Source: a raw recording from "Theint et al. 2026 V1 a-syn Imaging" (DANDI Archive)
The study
Lewy body dementias involve alpha-synuclein aggregates in cortical neurons and impaired visual perception. Thy1-jRGECO1a mice were injected in primary visual cortex (V1) with alpha-synuclein pre-formed fibrils, which seed aggregates, or a control solution, then imaged awake through a cranial window over the following months. The study asks how this pathology affects spontaneous and visually evoked neuronal activity.

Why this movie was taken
It is one of many recordings across mice, months and conditions, not selected for what it shows. It films upper-layer V1 in an awake, head-fixed mouse 1 month after injection; the file does not say which injection. jRGECO1a brightens in neurons and their processes when they fire; it does not report aggregates. Left: fluorescence. Right: the same field as rise above each pixel's 30th percentile, black 0% to white +77%; faint flickering grain is photon noise. Pixels are 1.1 µm. The clip has 150 frames, 0.4 s apart (four raw 10 Hz frames averaged), from 0 to 59.6 s of a longer recording. By protocol, gratings drifting in one of 8 directions were shown to the opposite eye for 1 s, with 3 s of gray between; onsets and directions are not in the file. Frames were rigidly aligned and smoothed; depth motion and bleaching are uncorrected. The view may be rotated or mirrored.

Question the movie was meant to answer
Which cells change in brightness while gratings are being presented, when, how strongly, and how are they distributed in the field?

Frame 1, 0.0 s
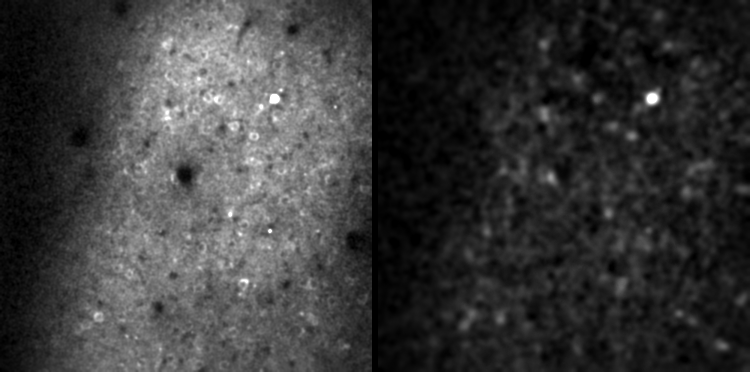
This is a patch of upper-layer visual cortex, where mostly excitatory pyramidal neurons sit in a dense mesh of dendrites and axons, the neuropil. When a Thy1-jRGECO1a neuron fires, calcium enters through voltage-gated channels, binds the indicator and brightens it; in V1 of these mice the signal then halves within about 110–180 ms (PMC6181368). Many cell bodies appear as rings because the indicator carries a nuclear export signal and stays in the cytoplasm, and the haze between them is labelled neuropil. The larger dark, round gaps are probably blood vessels crossing the plane, while the dim flank probably reflects poorer optical access, so quiet cells there are hard to judge.

In mouse V1, many neurons prefer particular grating directions, with preferences intermingled, so each stimulus should recruit a scattered subset. The experiment asks whether seeded alpha-synuclein changes this recruitment; this mouse's injection is unknown.

At this moment one cell body is strongly active, at or above the top of the +77% scale, while a few scattered cells are weakly raised. The neuropil is also modestly raised, by roughly a tenth, so the network is not fully at rest. Another compact bright spot in the fluorescence shows little rise, so its brightness is largely constant and not evidence of firing. One frame cannot show whether a grating is driving the active cell.

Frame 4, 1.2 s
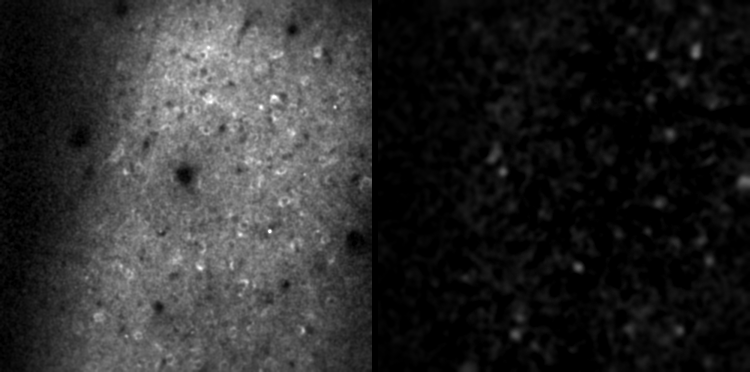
The strongly active neuron gradually stops firing and its calcium is cleared. It stays at or above the top of the scale until 0.4 s, is still raised by about half at 0.8 s, by less than 20% at 1.2 s. Signals in V1 neurons of these mice halve in roughly 110–180 ms after the last peak (PMC6181368), so this slower fall suggests that its spiking thinned out over several hundred milliseconds, with some spikes probably as late as about 0.8 s.

Other cells take brief turns rather than joining one burst. A cell beside the large vessel and another nearby peak at 0.4 s and fade by 0.8 s, when a neighbour of the first neuron brightens, and by 1.2 s a few different, scattered cells are weakly raised.

The neuropil also dims across the field, from about 9% above baseline to 3% by 0.4 s and to baseline by 1.2 s. This probably reflects fading shared input, perhaps after a grating or a spontaneous event, but a small depth shift could contribute.

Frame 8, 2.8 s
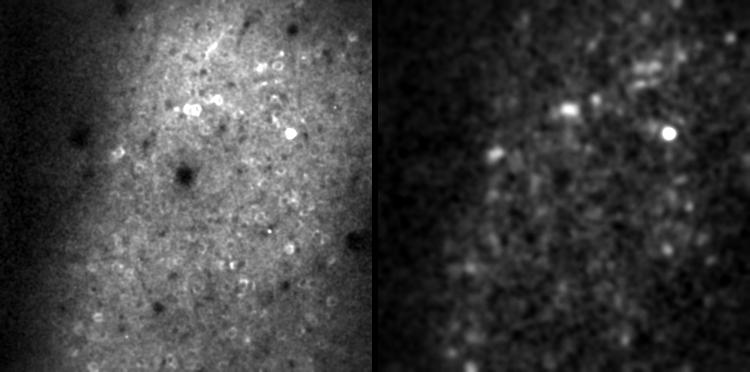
The network moves from a lull into a broader rise in activity. It is quietest at 1.6 s, then the neuropil climbs over about a second, to some 13% above baseline at 2.8 s across most of the well-lit field, probably as shared synaptic input arrives. One neuron climbs from moderate at 2.4 s to the top of the scale at 2.8 s, its soma filling with signal, which fits a burst of spikes. An adjacent pair brightens sharply in the same step, while most cells stay low. This sparse recruitment would suit a grating, but a spontaneous event would look similar.

Activity in single cells turns over quickly. One neuron is bright at 2.0 s and nearly gone at 2.4 s, which the fast calcium clearance known for these neurons allows, so it need not have left focus. From 2.0 s a thin process, probably a dendrite, also becomes visible in the fluorescence with only a small rise. It may carry calcium of its own, or the plane may have shifted slightly toward it; several cell rings change a little too. The field-wide neuropil rise is better explained by activity.

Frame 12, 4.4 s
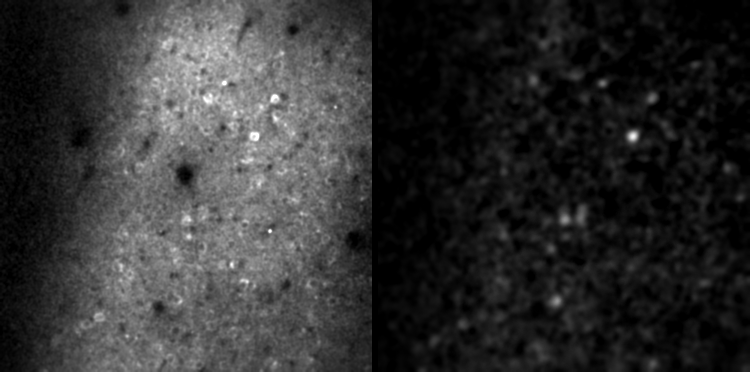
The broad rise ends and activity returns to a few scattered cells. The neuropil holds at about 16% above baseline through 4.0 s, then falls to 5% by 4.4 s, so the elevation lasted roughly 2 s. That is long for the response to one 1 s grating, so a spontaneous or arousal-linked event may have contributed.

Within the rise, cells differ in timing. The adjacent pair drops by 3.2 s, just as a neighbour peaks and then fades. The strongest neuron stays at the top of the scale through 3.6 s, consistent with sustained firing, is only moderately raised at 4.0 s and weak at 4.4 s. Calcium clearance in these neurons is fast enough to explain that stepwise fall, so the cell need not have left focus. The dendrite-like process fades over the same frames.

A different neuron, now a clear ring, appears at 4.0 s and stands out more strongly by 4.4 s while the neuropil falls, which suggests real firing. The neuron that dominated the opening frame is raised again at 4.0 s, one grating interval after its first burst. A visual response would give that spacing, though two events prove little.

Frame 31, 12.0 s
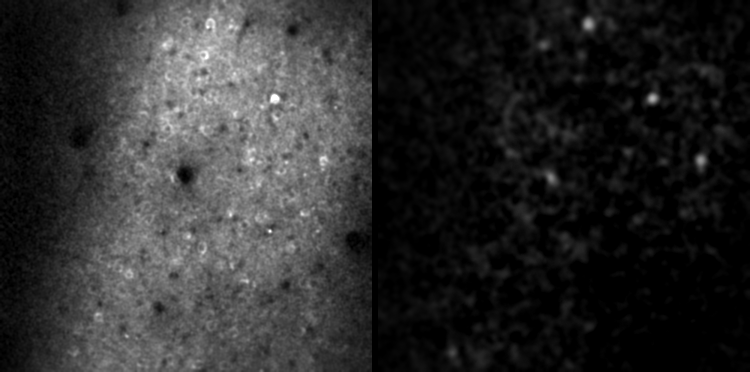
The network drops into deep lulls separated by two brief rises, then becomes active with mostly different cells. The neuropil is lowest near 5.2 s, about 9% below its resting level. At 5.6 s one neuron not prominent at 4.4 s fires strongly, and at 6.0 s it reaches the top of the scale while the neuropil jumps to about 8% above baseline and several other somata join. This shared event lasts about one 0.4 s step: by 6.8 s almost nothing is raised, and at 8.0 s only one small cell or process stands out. A few somata brighten at 8.4 s, and the neuropil peaks again at 8.8–9.2 s. By 9.6 s it is already fading while one neuron is near the top of the scale; that neuron is weaker by 10.8 s, while another stays raised and a new one joins.

At 12.0 s the set changes again, and the neuron that dominated the opening frame and was weakly raised at 4.4 s returns more strongly. Its bursts at 0, 4.0 and 12.0 s are multiples of 4 s, the spacing of the gratings. The rise at 6.0 s falls between them, so spontaneous or arousal-linked activity probably contributes to the neuropil as well.

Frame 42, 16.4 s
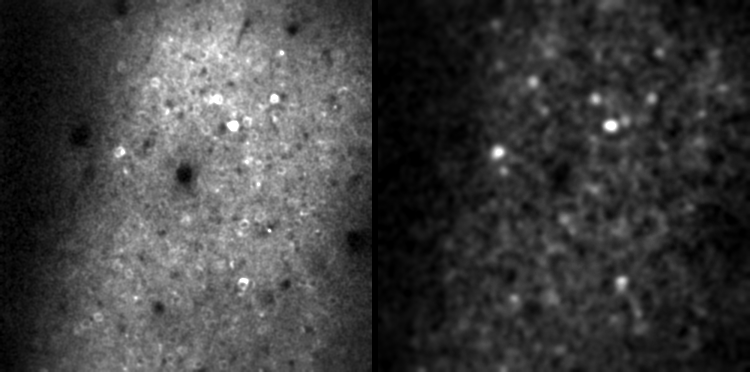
The network falls silent, recovers a low level of activity, then jumps into another field-wide activation. By 12.8 s only two cells stand out, and at 13.6 s nothing exceeds baseline, the neuropil included. Cell rings remain visible, so the silence probably reflects withdrawn shared input.

From 14.0 to 16.0 s the neuropil hovers only a few percent above baseline while scattered somata take turns. A neuron and its neighbour peak at 14.8 s and are weak by 15.6 s, when a lower cell fires strongly and stays raised. At 16.0 s the neuron active in the opening frame joins it as strongly as at 12.0 s. Its bursts at 0, 4.0, 12.0 and 16.0 s keep to multiples of 4 s, which makes grating drive of this cell likely.

At 16.4 s the neuropil rises in one step to about 14% above baseline, close to the level of 3–4 s, and two other neurons reach the top of the scale, one having been moderately active at 14.4 s. A dendrite-like process is visible at 15.6 s with little rise, either from its own weak calcium signal or from a slight change of focus.

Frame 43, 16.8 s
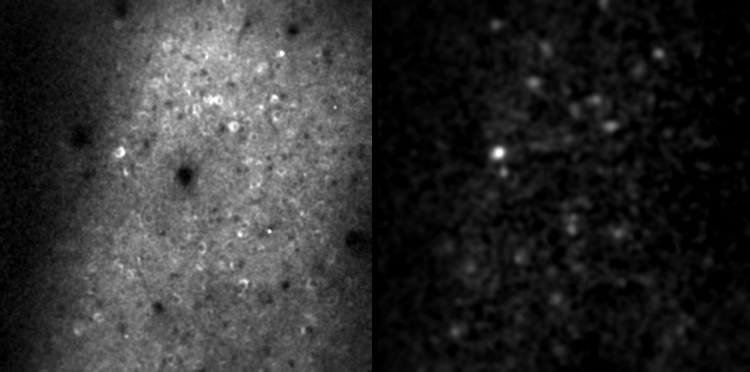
The broad activation collapses within one 0.4 s step, leaving one neuron strongly active. The neuropil falls from about 14% to 3% above baseline across the field, as if shared input had stopped. One of the two strongest neurons drops from the top of the scale to moderate, and the lower cell that had been firing since 15.6 s loses most of its rise. The other top neuron, beside the dim flank, stays at the top with a weakly raised small neighbour, so it is probably still spiking. A few scattered cells remain weakly raised.

Calcium clearance can explain this speed. In V1 neurons of these mice the signal halves in about 110–180 ms (PMC6181368), so a population that stops firing together should lose most of its signal within one step; the slower decay of the opening neuron probably reflected continued spikes. Some rings sharpen or fade slightly, but quiet cells change little more than in an ordinary step, so depth movement is probably a minor contributor. What ended is therefore most likely a shared drive lasting less than a second.

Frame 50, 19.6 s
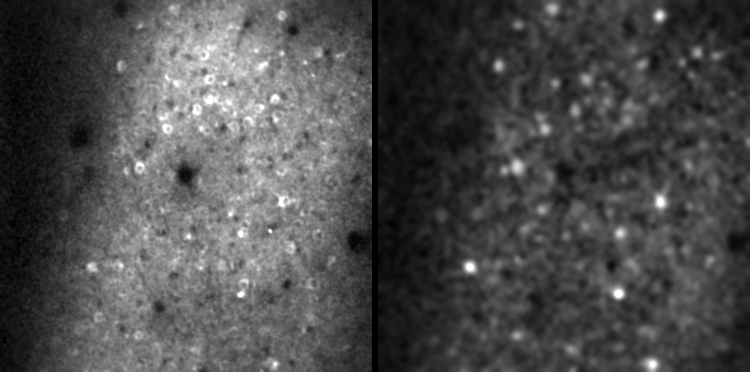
The network passes through another lull, then recruits a new, widespread set of cells as the neuropil brightens. The neuropil is back at baseline at 17.2 s, yet a neuron far from the flank, briefly active at 1.6–2.0 s, fires strongly then and at 17.6 s, so single cells can be driven without obvious shared input. The flank neuron fades steadily, while a separate cell touching it on the flank side brightens at 17.2 s, peaks at 17.6 s and is nearly gone by 18.4 s. Two adjacent neurons therefore fire in turn.

Scattered somata build up from 18.8 s, before the broad neuropil rise, which starts at 19.2 s and jumps to about 19% above baseline at 19.6 s, its highest so far, while vessels stay dark. Several widely spaced neurons then reach or approach the top of the scale, while one strong at 18.8–19.2 s drops.

One grating interval after the activity of 15.6–16.4 s, another presentation is plausible, but the size of this rise suggests added arousal or movement. Some rings change as it develops, so a small focus shift may distort individual cells.

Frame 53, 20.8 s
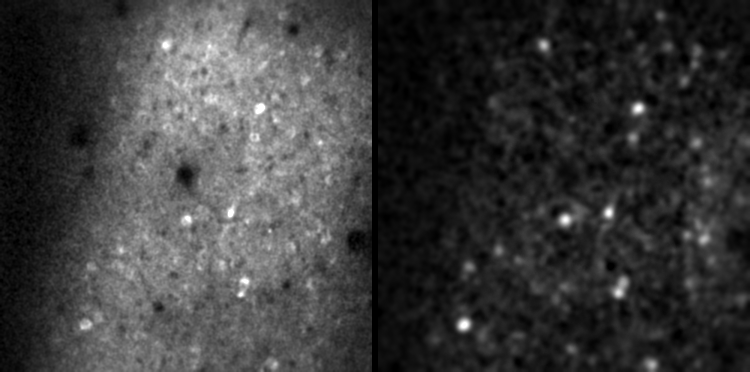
The broad activation peaks and then collapses into a small set of still-active neurons. The neuropil is about 27% above baseline at 20.0 s, the strongest so far, stays there at 20.4 s and falls to about 10% by 20.8 s, lingering beside the vessel on the well-lit flank.

Somata follow their own timing. One lower neuron, already strong, is joined by its adjacent neighbour, the cell that fired from 15.6 s; both reach the top of the scale at 20.4 s, then fade together. A cell below the central vessel and another farther up also peak by 20.4 s and remain bright. A tapered neuron with faint processes is strong at 20.8 s, when a cell near the dim flank reaches its peak, so some firing probably outlasts the shared input.

Some rings weaken between 19.6 and 20.0 s, so focus may have shifted a little, but many active somata stay in place through the collapse, which calcium clearance is fast enough to explain. The collapses at 16.8 and 20.8 s are 4 s apart, and the same lower cell fires in both rises, strengthening the case for grating-linked drive on top of a strong, perhaps arousal-related, field-wide event.

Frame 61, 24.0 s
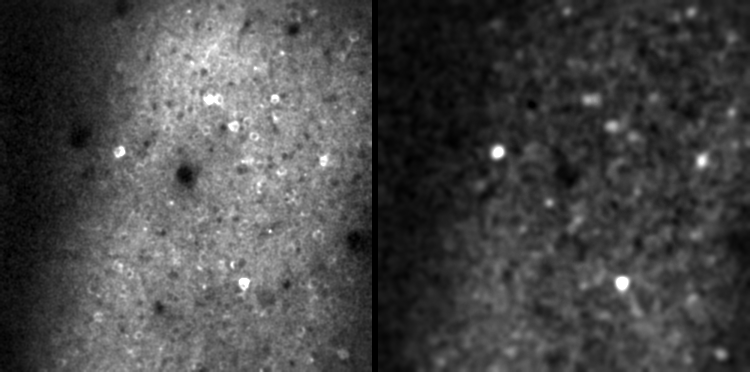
The network sinks into another lull after the collapse, then starts a new field-wide rise at 24.0 s. Shared input lingers: the neuropil is still about 11% above baseline at 21.2 s and near baseline from 21.6 to 23.2 s. Meanwhile neurons fire in turn. The tapered neuron stays bright to 21.2 s, then a neighbour, at the top of the scale at 21.6 s, is strong at 22.0 s and declines by 22.8 s, slowly enough to suggest continued spikes. Another neuron peaks at 22.8 s.

A lower neuron, one of the pair active at 20.4 s, fires by 23.6 s, before the neuropil rises. At 24.0 s it and a neuron beside the dim flank reach the top of the scale, another near the well-lit edge comes close, and a process below the lower one, perhaps its dendrite, also brightens. Most rings were already sharp at 23.6 s, so the neuropil rise, to about 17%, is hard to blame on movement.

The lower neuron's bursts began at 15.6, about 20.0 and 23.6 s, and the neuropil peaked at 16.4, 20.0 and 24.0 s. Both spacings are close to the 4 s grating interval, so visual drive of this cell is likely.

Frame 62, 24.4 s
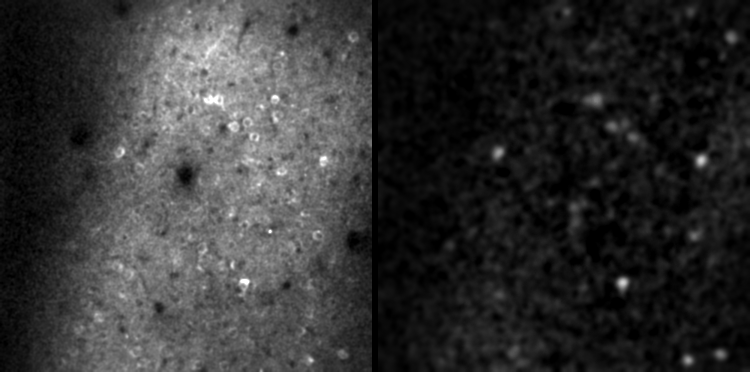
The field-wide rise ends almost as soon as it began: the neuropil drops from about 17% to 5% above baseline within 0.4 s, leaving a few scattered neurons active. The lower neuron and the one beside the dim flank fall from the top of the scale but stay clearly raised, so they probably fired on into this step. The neuron near the well-lit edge stays strong, while one toward a corner and another small one near the opposite edge brighten, so recruitment is not simply shutting off.

Fast calcium clearance explains the collapse without movement: the outlines of quiet cells change no more than in an ordinary step. A dendrite-like process is visible in the fluorescence with little rise, and the process below the lower neuron disappears, so small local changes of focus or of dendritic calcium remain possible.

The neuropil was raised for less than about 0.8 s, and its falls by 16.8, 20.8 and 24.4 s are about 4 s apart, matching the grating interval. Each is consistent with a short visual response that ends as the grating stops, although a startle-like movement at each onset could add to that rhythm.

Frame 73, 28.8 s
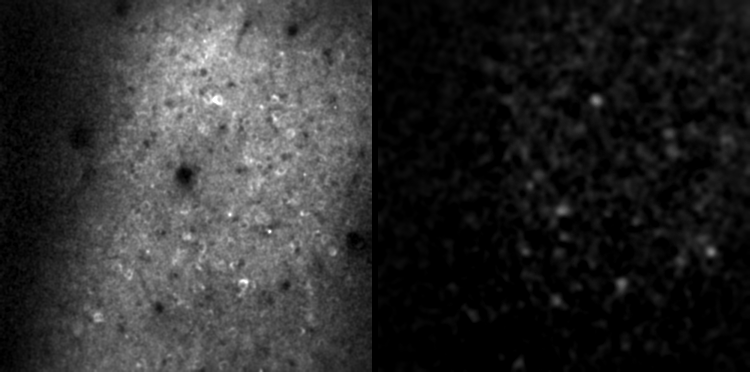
The network falls nearly silent, rises broadly again, then subsides to a few weakly active cells. At 25.2 s almost nothing is raised although many cell rings are still visible, so this lull probably reflects withdrawn input more than lost focus.

By 26.0 s the neuropil is about 8% above baseline across much of the well-lit field and three widely spaced neurons are at or near the top of the scale. At 26.4 s two of these are dimmer but still raised, while several other somata join. The third falls to about a third of its rise, which calcium clearance in these neurons allows once spiking stops. As the neuropil falls at 27.2 s, a new neuron reaches the top and an adjacent pair brightens, so some firing outlasts the shared input. By 28.8 s one of that pair is weakly raised.

This rise comes about 2 s after that at 24.0 s, in what should be the gray interval between gratings, so it points to spontaneous or arousal-linked activity, or responses to the grating's end. It does not cancel the 4 s spacing of the earlier bursts. Near 28.0 s, when another grating would be due, only the lower neuron is weakly raised, as expected if some directions drive few cells here.

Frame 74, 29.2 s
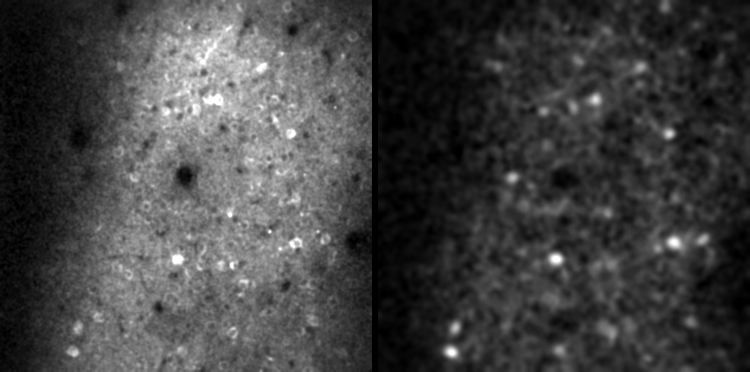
Scattered neurons become active together within one 0.4 s step as the neuropil brightens to about 15% above baseline across the well-lit field, consistent with renewed shared input. A neuron below the central vessel, a ring-shaped one toward the well-lit edge and one near the dim lower corner reach or approach the top of the scale. The corner cell's neighbour, a cell beside the vessel on its dim-flank side and two farther up are moderately to strongly raised, while most cells stay low. The neuron below the vessel looks filled, probably because its cytoplasm is so bright that it blurs over the nucleus, from which the indicator is largely excluded.

A dendrite-like process becomes visible and some rings emerge, so a small focus shift may add to the picture, but quiet cells change no more than usual, and the strongest rises are better explained by firing.

This follows the 26.0 s rise by about 3 s and the 24.0 s rise by about 5 s, so it falls off the 4 s sequence of the earlier bursts. It is more likely a spontaneous or arousal-linked event than a response to a new grating.

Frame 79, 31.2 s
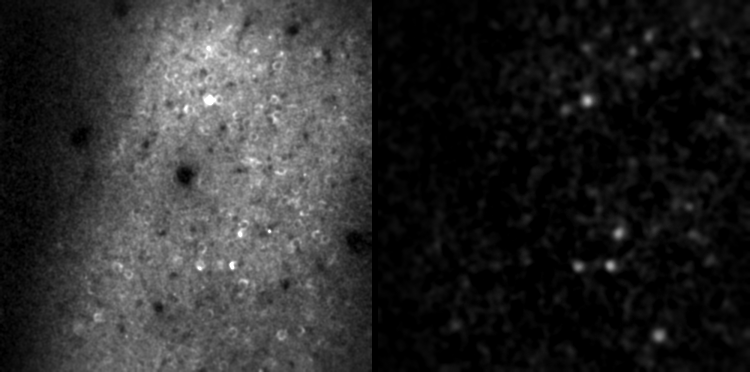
The network trades one brief, shared activation for a sequence of individually active neurons, then falls almost silent. The neuropil weakens to about 8–9% above baseline by 29.6–30.0 s, holds near 10% to 30.8 s and drops to near baseline by 31.2 s, as if shared input faded, lingered weakly and stopped.

One lower neuron holds near the top of the scale from 29.6 to 30.8 s, then is only moderately raised, consistent with sustained spiking followed by clearance. It stays in place while the dendrite-like process fades and returns, so focus shifts explain its signal poorly. Farther up, a neuron peaks at 30.0 s and neighbours brighten at 30.4 s. By 31.2 s another upper soma is raised and three other lower neurons are newly raised, so some cells fire without evident shared input.

The neuron below the vessel had lost about half its rise by 29.6 s and faded further over the next second, which fits a brief burst followed by calcium clearance. All this falls in the gray interval by the earlier 4 s spacing, so much of it is probably not driven directly by a grating.

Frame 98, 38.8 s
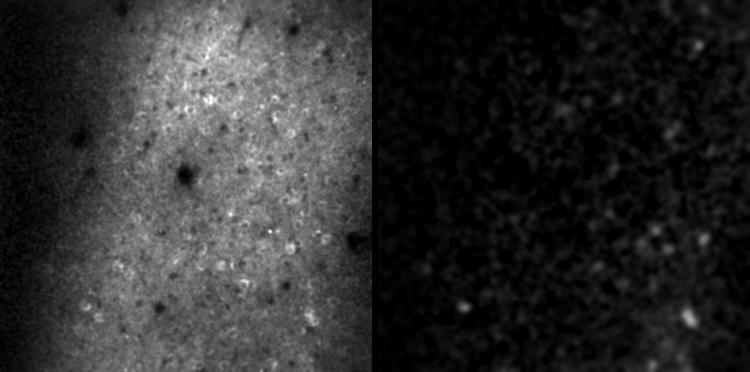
The network runs through two sparse, selective activations with little shared input. From 31.6 s a neuron below the central vessel fires at the top of the scale, and at 32.0 s the neuron that dominated the opening frame joins it. At 32.4 s a cell beside the vessel follows, as it did at 0.4 s. Those two cells thus return together 32 s later, the time eight gratings would take. The neuropil is only about 5% above baseline, so a few cells are strongly driven without a field-wide rise.

By 33.6 s the active set has turned over, to a tight cluster toward the well-lit edge and scattered cells, including two neighbours near the lower corner. Most of the field is then quiet, but at 35.6–36.0 s the lower neuron that fired at 15.6 and 23.6 s returns to near the top of the scale, joined by 36.4 s by a neuron that had fired at 4.0–4.4 s. At 38.8 s one of the two lower-corner neurons is raised again.

These bursts near 32 and 36 s keep the 4 s spacing, so gratings probably still drive selected neurons here. The neuropil is the poorer stimulus marker.

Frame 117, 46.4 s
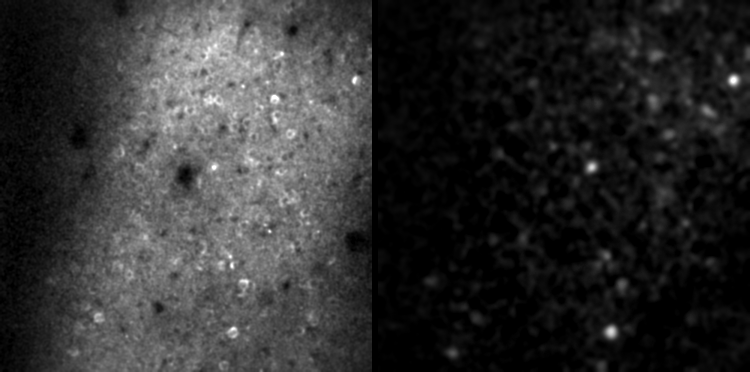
The network produces another broad, brief activation, falls almost silent, then recovers with different sets of active cells. At 39.6–40.0 s the neuropil is about 10% above baseline across much of the well-lit field, probably as shared input arrives, and widely spaced somata approach the top of the scale. It is below its resting level by 40.8 s. At 41.2 s a different upper neuron leads, and at 41.6 s another reaches the top of the scale almost alone and fades by 42.4 s.

Scattered cells return at 44.0 s: the opening-frame neuron, one near the well-lit edge, one beside the vessel and one near the dim lower corner. The same four were active at 12.0–12.4 s, exactly eight grating intervals earlier, so a repeated stimulus is a likelier cause than chance. Activity almost vanishes at 45.2 s, when the opening-frame neuron is still visible as a ring with almost no rise; it has stopped firing and cleared its calcium rather than left focus.

At 46.4 s three distant neurons are strong, but the neuropil recovers only slightly, mainly in the upper well-lit region. This falls in the expected gray interval, so spontaneous activity is likelier.

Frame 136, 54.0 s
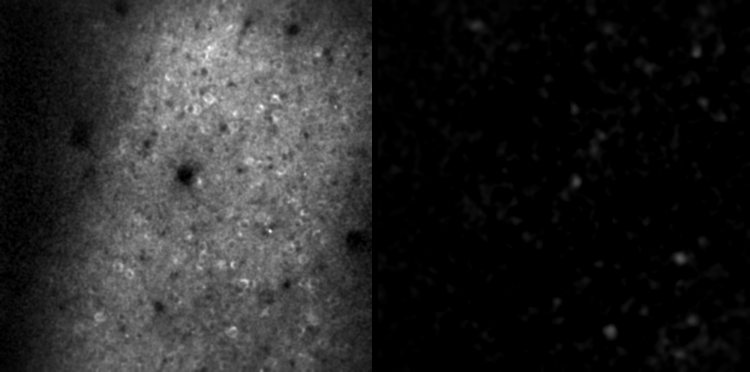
The network drops into a lull, fires a small selective set at 48.0 s, then goes through a broad rise in which neuropil and cell bodies largely separate. At 47.6 s the neuropil is below its resting level, yet a lower neuron is firing strongly, as is another farther up. At 48.0 s the lower neuron, the opening-frame neuron and an upper neighbour are all near the top of the scale, with a weaker cell beside the dim flank and a modest neuropil rise of about 6%. The lower, opening-frame and flank neurons were also active together at 16.0 s, eight grating intervals earlier, so a grating is the likely drive. The lower neuron is at the top again at 48.8 s and has lost its signal by 50.4 s.

The neuropil is then about 7–8% above baseline through most of 50.0–51.6 s while few somata are strong, notably a cell near the dim lower corner at 51.6 s. Probably many inputs arrive while few labelled cells here reach threshold. Activity stops by 52.4 s and is almost absent at 54.0 s. Many rings remain visible, favouring a real lull.

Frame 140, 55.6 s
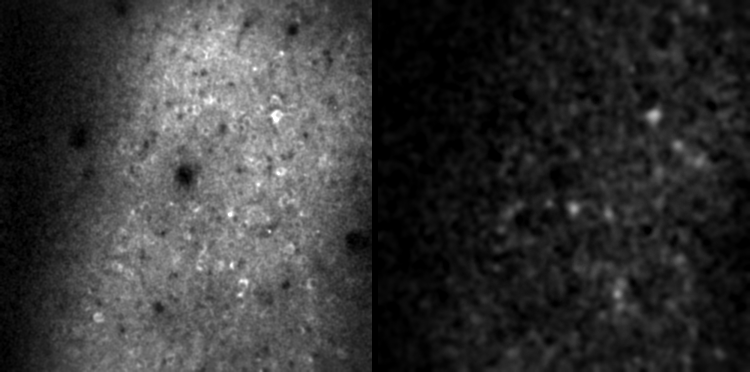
The network climbs out of the lull through a sequence of individual neurons, and a field-wide rise in the neuropil comes last. By 54.4 s a neuron above the central vessel and another at the well-lit edge fire strongly, with only faint, patchy neuropil brightening. The first peaks at 54.8 s, its soma filled with signal, is moderate at 55.2 s and has lost most of its rise by 55.6 s, slowly enough to suggest a few late spikes before calcium clearance. A cell near the dim lower corner is strong only at 54.8 s, while one below the central vessel stays raised from 54.8 to 55.6 s, suggesting continued or repeated spiking.

At 55.6 s the neuropil brightens to about 9% above baseline across the well-lit field, probably as shared input arrives, and a previously quiet upper neuron becomes the strongest. A faint ring was already visible there, favouring real firing, but other rings change in that step, so a small depth shift may contribute. The early firing falls in the expected gray interval, whereas the rise at 55.6 s is on the 4 s sequence set by the lower neuron's bursts at 15.6, 23.6 and 35.6 s, so a grating may just have begun.

